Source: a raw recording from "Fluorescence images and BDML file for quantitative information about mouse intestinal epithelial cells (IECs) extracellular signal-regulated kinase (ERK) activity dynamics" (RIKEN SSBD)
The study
ERK activity was imaged in mouse small-intestinal epithelium, in a living mouse and in organoids, using the nuclear FRET sensor EKAREV-NLS. Organoid experiments have a 5-frame baseline and a 30-frame run after TPA, EGF or a kinase inhibitor. Only part of the study is available.

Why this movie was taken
It is the baseline before an EGFR inhibitor; no drug is added here. The organoid, in Matrigel, was grown from an Apc-delta716 mouse small-intestinal adenoma. The sensor was delivered by lentivirus, so only some cells carry it. Left, grey: sensor brightness (CFP+FRET), showing nuclei. Right: FRET/CFP ratio, blue (1.55, lower ERK activity) through cyan, green and yellow to red (2.61, higher), dimmed by brightness; this range is specific to this movie. Top: maximum projection of 7 confocal planes 10 µm apart, with ratio from the brightest plane. Bottom: plane 4 alone. 0.414 µm/pixel; 5 frames, 60 s apart, 0 to 4.0 min. Background subtracted, lightly smoothed, fixed contrast, gamma 0.7; drift not corrected. Colour outside nuclei (debris, autofluorescence) does not report ERK.

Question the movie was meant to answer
What is the ERK sensor ratio in the nuclei of this untreated adenoma organoid, and does it differ between cells or over the baseline?

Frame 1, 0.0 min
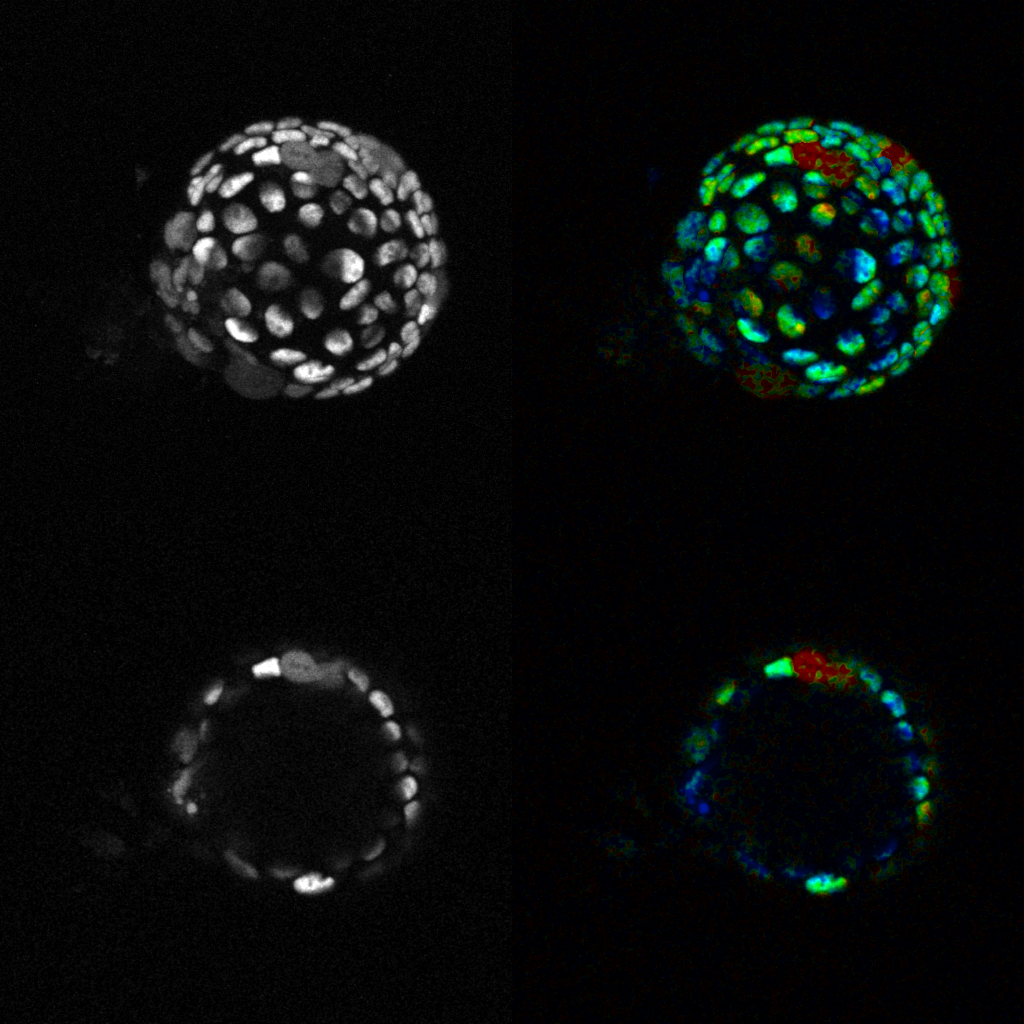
This organoid is a hollow sphere of Apc-mutant adenoma epithelium: in the single plane, one layer of nuclei rings an unlabelled lumen. It has the cystic form, without crypt buds, that is typical when Apc loss keeps Wnt signalling on. In intestinal epithelium, EGFR family receptors drive Ras, Raf and MEK to activate ERK, which promotes proliferation. EKAREV-NLS reports the nuclear balance between ERK and opposing phosphatases, so this untreated run sets the level against which EGFR dependence can be tested.

ERK activity is already uneven. Most sensor-carrying nuclei have low to middle ratios, and a few, sometimes beside low neighbours, are higher. Other work has described ERK pulses in single intestinal cells, so these could be cells caught at different phases, or stable differences; one frame cannot tell. Patchy ratios within a nucleus probably reflect noise and joins between projected planes.

Several large, dim bodies in the wall, far bigger than the nuclei, have the highest ratios. They may be mitotic cells whose sensor has spread through the cytoplasm after nuclear envelope breakdown; Cdk1 is known to phosphorylate EKAREV, so their ratio should not be read as ERK. Swollen or damaged cells remain an alternative. Fragmented, low-ratio material at one side of the wall may be dying cells.

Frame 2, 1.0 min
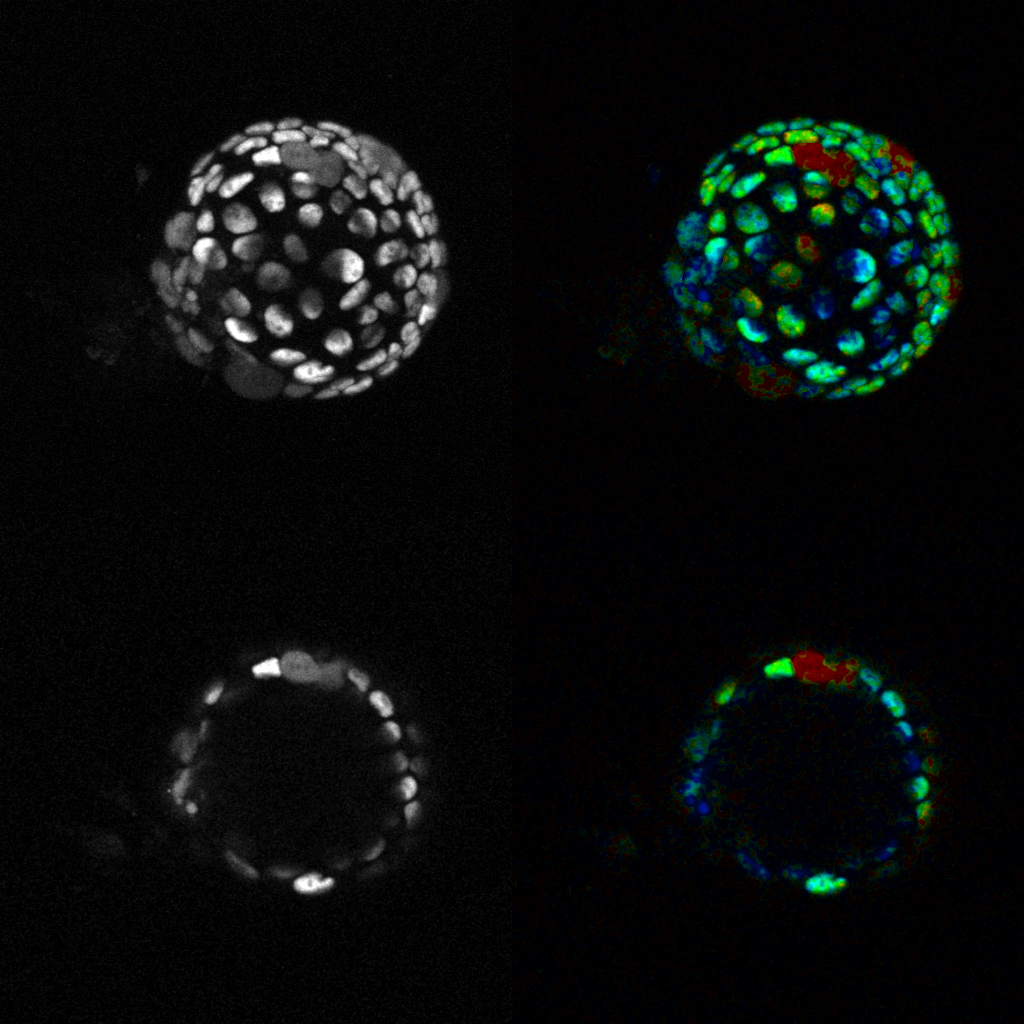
Over this minute the epithelium mostly holds its ERK pattern. Nuclei with higher ratios stay high, and the low nucleus near the middle of the facing wall stays low beside them, so most differences between cells outlast a single frame. That argues against pure noise, but one minute is too short to separate stable cell states from slow pulses: pulses described in other intestinal epithelium last many minutes. Persistence probably reflects each cell's own balance between receptor-driven MEK input and phosphatases.

One small, dim nucleus in the facing wall reads higher than before. Its ERK activity may be rising, but its weak signal makes the ratio noisy, so it needs further frames. Slight upward shifts elsewhere, for example along the rim, are within likely flicker.

The large, dim bodies keep their shape and very high ratio. Mitosis, which usually lasts tens of minutes, and swollen cells both remain possible. The fragmented, low-ratio material also persists.

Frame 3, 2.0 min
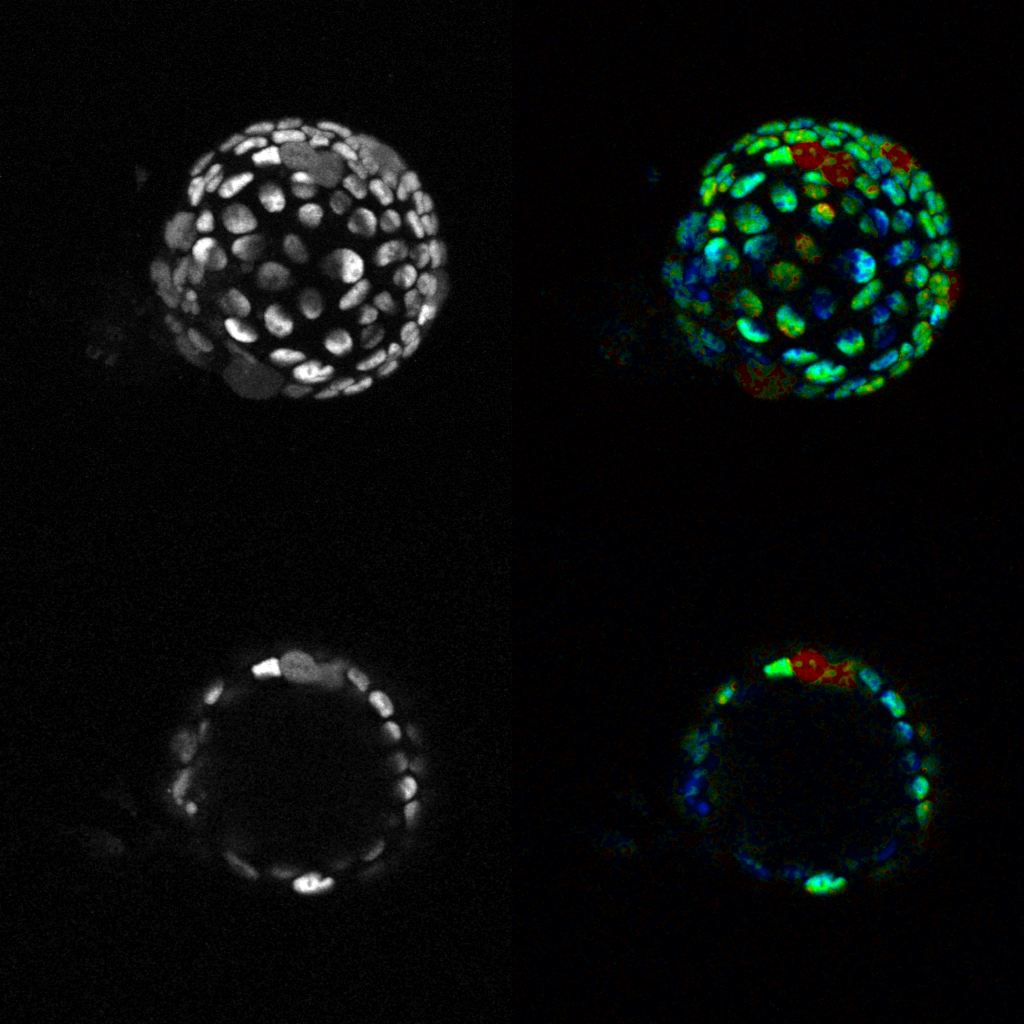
The epithelium keeps its cell-to-cell ERK pattern for a second minute: the higher nuclei in the facing wall stay higher, and the low nucleus among them stays low. With no drug added, this fits kinase input and phosphatase activity staying near balance in each cell, though slow pulses remain possible.

The mean nuclear ratio moves by less than 0.01 over this minute, around the rim as in the facing wall, and the fragmented material edges up if anything. Single nuclei shift up or down by about 0.05, the size of the usual scatter, so no shared change in ERK is under way. The small, dim nucleus that read higher at 1.0 min falls back from about 2.4 to 2.3, so its apparent rise was probably flicker.

The large bodies remain the highest, near the top of the scale, with unchanged outlines. One, an oval about 16 by 13 µm, has a narrow, broken dark band about 8 µm long across its middle, in this frame and the two before. Condensed chromosomes that exclude the sensor would leave such a gap, so a mitotic cell with aligned chromosomes is plausible; a row of nucleoli in one enlarged nucleus could look similar. No such band shows in the largest body, for which swelling or damage remains as likely.

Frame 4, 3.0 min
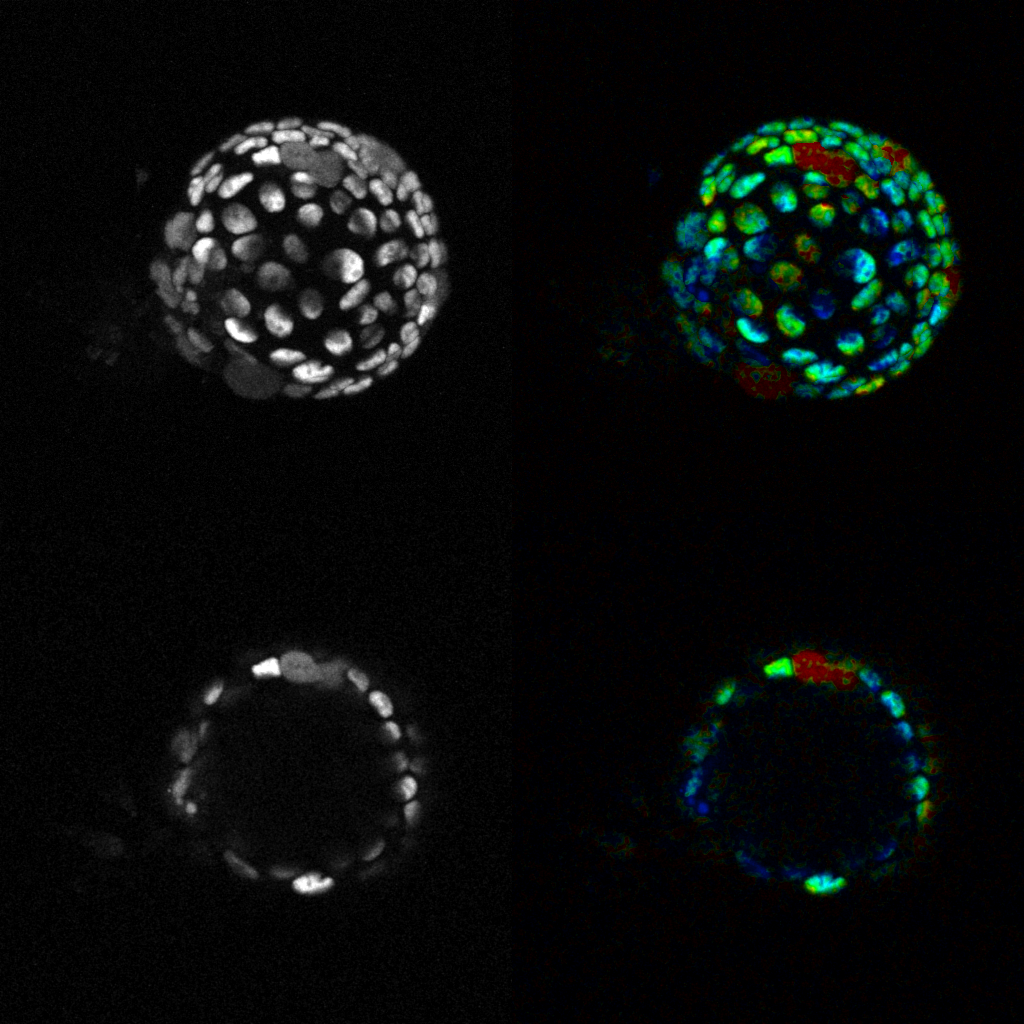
The epithelium again keeps its uneven ERK pattern. The mean nuclear ratio slips by only about 0.01, with slightly more nuclei down than up, which is within the usual scatter. The largest dim body becomes more uniformly high, but the abutting pair of bodies stays level and the fragmented material barely moves, so these structures do not change together and no coordinated ERK response is visible.

Individual nuclei shift in opposite directions: a large one in the upper facing wall rises modestly, from about 1.94 to 2.00, while a nearby one loses part of its highest-ratio patch although its average holds at about 2.13. Neighbours do not follow in sequence, so there is no sign of ERK activity spreading from cell to cell, as it does by EGFR-ligand release in some other epithelia [PMC8548211]. The rising nucleus could be starting a pulse, but one step this small is not enough to say so.

The low nucleus in the facing wall stays low, near 1.6, beside higher ones. Each cell's setting of the pathway therefore probably changes more slowly than this baseline can resolve.

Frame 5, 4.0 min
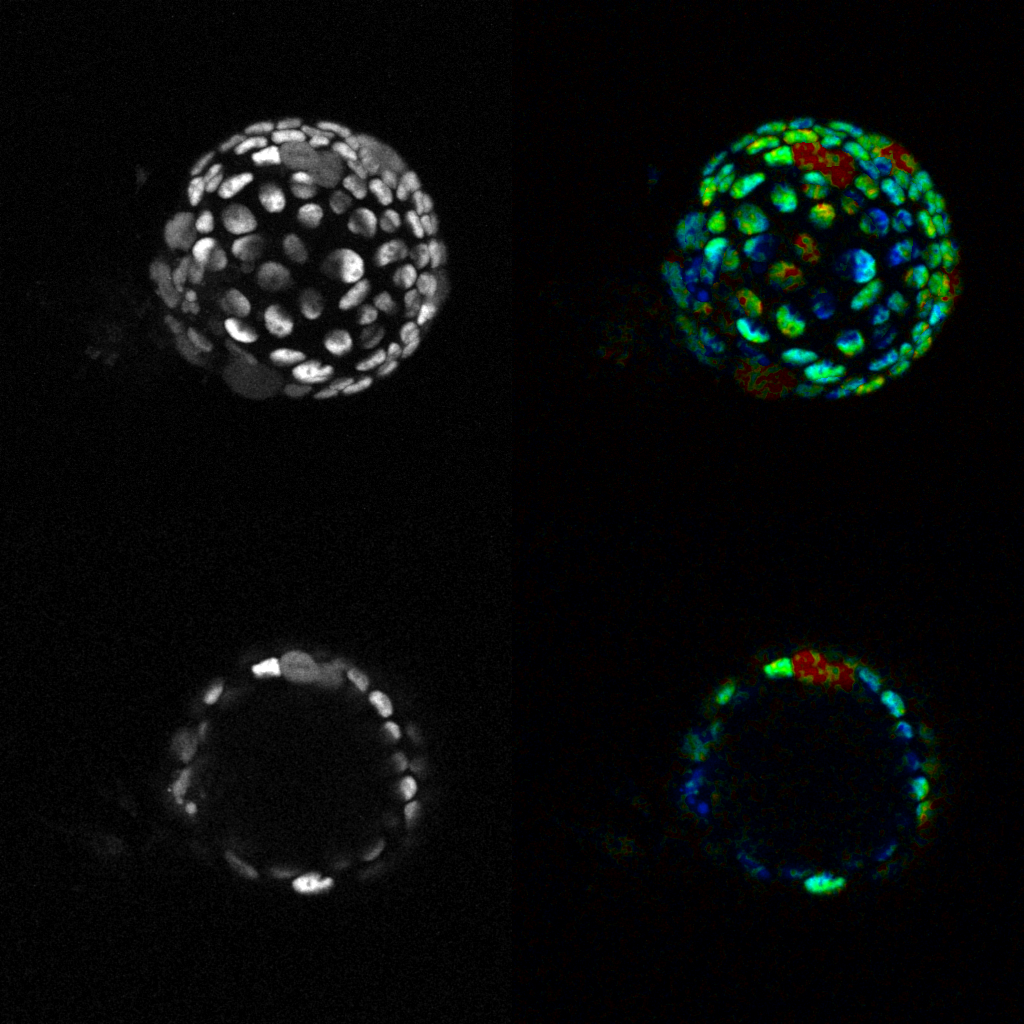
The epithelium ends the baseline with the ERK pattern it began with: most nuclei at low to middle ratios, a few persistently higher, and the low nucleus in the facing wall still low. Four minutes without a shared rise or fall, the mean staying within about 0.02, suggest that kinase input and phosphatase activity stay near balance, with a different set point in each cell, though slow pulses cannot be excluded.

Two high nuclei near the middle of the facing wall, including the small, dim one, gain larger highest-ratio patches. The small one returns towards its 1.0 min level, as flicker would. The larger has edged up at every step, from about 2.12 to 2.26, so it is the better candidate for a slow ERK rise. However, both are dim and have brightened by about 9%, which could reflect a slight focus shift, low neighbours do not follow, and about one such steady run is expected by chance among so many nuclei. The nucleus that rose in the upper facing wall at 3.0 min slips back, so it was probably not starting a pulse.

The largest dim body turns patchier again while the abutting pair holds, all without changing shape. The dark band inside one of the pair persists, which keeps mitosis open but does not settle it. Whether EGFR sustains the higher ERK activity needs the inhibitor run: a real response should exceed this flicker and persist.

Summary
This adenoma organoid is a hollow epithelial sphere about 120 µm across. Apc loss keeps Wnt signalling on, and Apc-mutant intestinal organoids are known to grow as such budless cysts [PMC5833359]. ERK activity in each cell reflects kinase input through Ras, Raf and MEK, usually driven by EGFR family receptors, against phosphatases; EKAREV-NLS reports that balance in the nucleus.

At 0.0 min, most nuclei have low to middle ratios, with a few higher ones beside low neighbours. This pattern persists in every later frame, and the mean stays level, with no shared dip or rise. One small, dim nucleus reads higher at 1.0 min, falls back at 2.0 min and rises again at 4.0 min, as flicker would. A larger dim nucleus edges up at each step, while one that rose at 3.0 min slips back at 4.0 min. No cell visibly completes division or is extruded, and no activity spreads between neighbours. Over four minutes, each cell probably stays near its own signalling balance, although slow pulses remain possible.

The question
The movie answers this largely, within its short span. Read back from the display scale, the median of about 75 outlined nuclei is about 1.94, and nine in ten lie between about 1.7 and 2.15. The lowest is about 1.64 and the highest averages about 2.33. Cells clearly differ: the spread between nuclei (SD about 0.13) is over three times the frame-to-frame scatter within one (about 0.04), and their rank order is nearly the same at start and end. Over the baseline, the mean stays between 1.92 and 1.94, so there is no sustained shared rise or fall. The one nucleus that climbs steadily, from about 2.12 to 2.26, is dim and brightens slightly, so it cannot be separated from chance or a focus shift. These values come from a colour display with plane joins; the original CFP and FRET stacks and a longer recording are needed to test for pulses. The large bodies should not be counted as nuclei with high ERK.

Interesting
1. Several large, dim bodies keep ratios near the top of the scale and fixed outlines. One, about 16 by 13 µm, has a narrow, broken dark band about 8 µm long across its middle in all five frames. This could be a plate of mitotic chromosomes in a cell whose sensor has spread through the cytoplasm; Cdk1 probably phosphorylates this type of sensor at M-phase entry even when MEK is blocked [PMC6337290], which would explain the ratio. Nucleoli in one enlarged nucleus, or swollen, damaged or autofluorescent cells, remain alternatives, especially for the largest body, which shows no band. I am sure of the size, ratio and band, not the identity. A DNA and membrane stain, a viability dye, unlabelled controls and a phosphorylation-site mutant sensor would separate these.

2. Fragmented, low-ratio material stays clustered at one side of the wall, beside low-ratio nuclei. It may mark a site of cell death. In human colonic monolayers, apoptotic cells set off ERK waves in their neighbours [PMC9499537]; no such wave is seen here, so any death may be older or may not signal this way. Confidence is low, because dim signal or altered sensor could also lower the ratio. Caspase-3 and phospho-ERK staining, or a longer movie with a caspase reporter, would test this.

3. Rim nuclei, seen edge-on, are often only about 5 µm thick and 14 µm long, while facing nuclei look rounder, suggesting a thin epithelium stretched by lumen pressure. Stretch can activate EGFR and ERK in other epithelia [PMC10530101]. The flattening is fairly clear; a link to ERK is a guess. Puncturing or inflating the lumen while recording the ratio would test it.

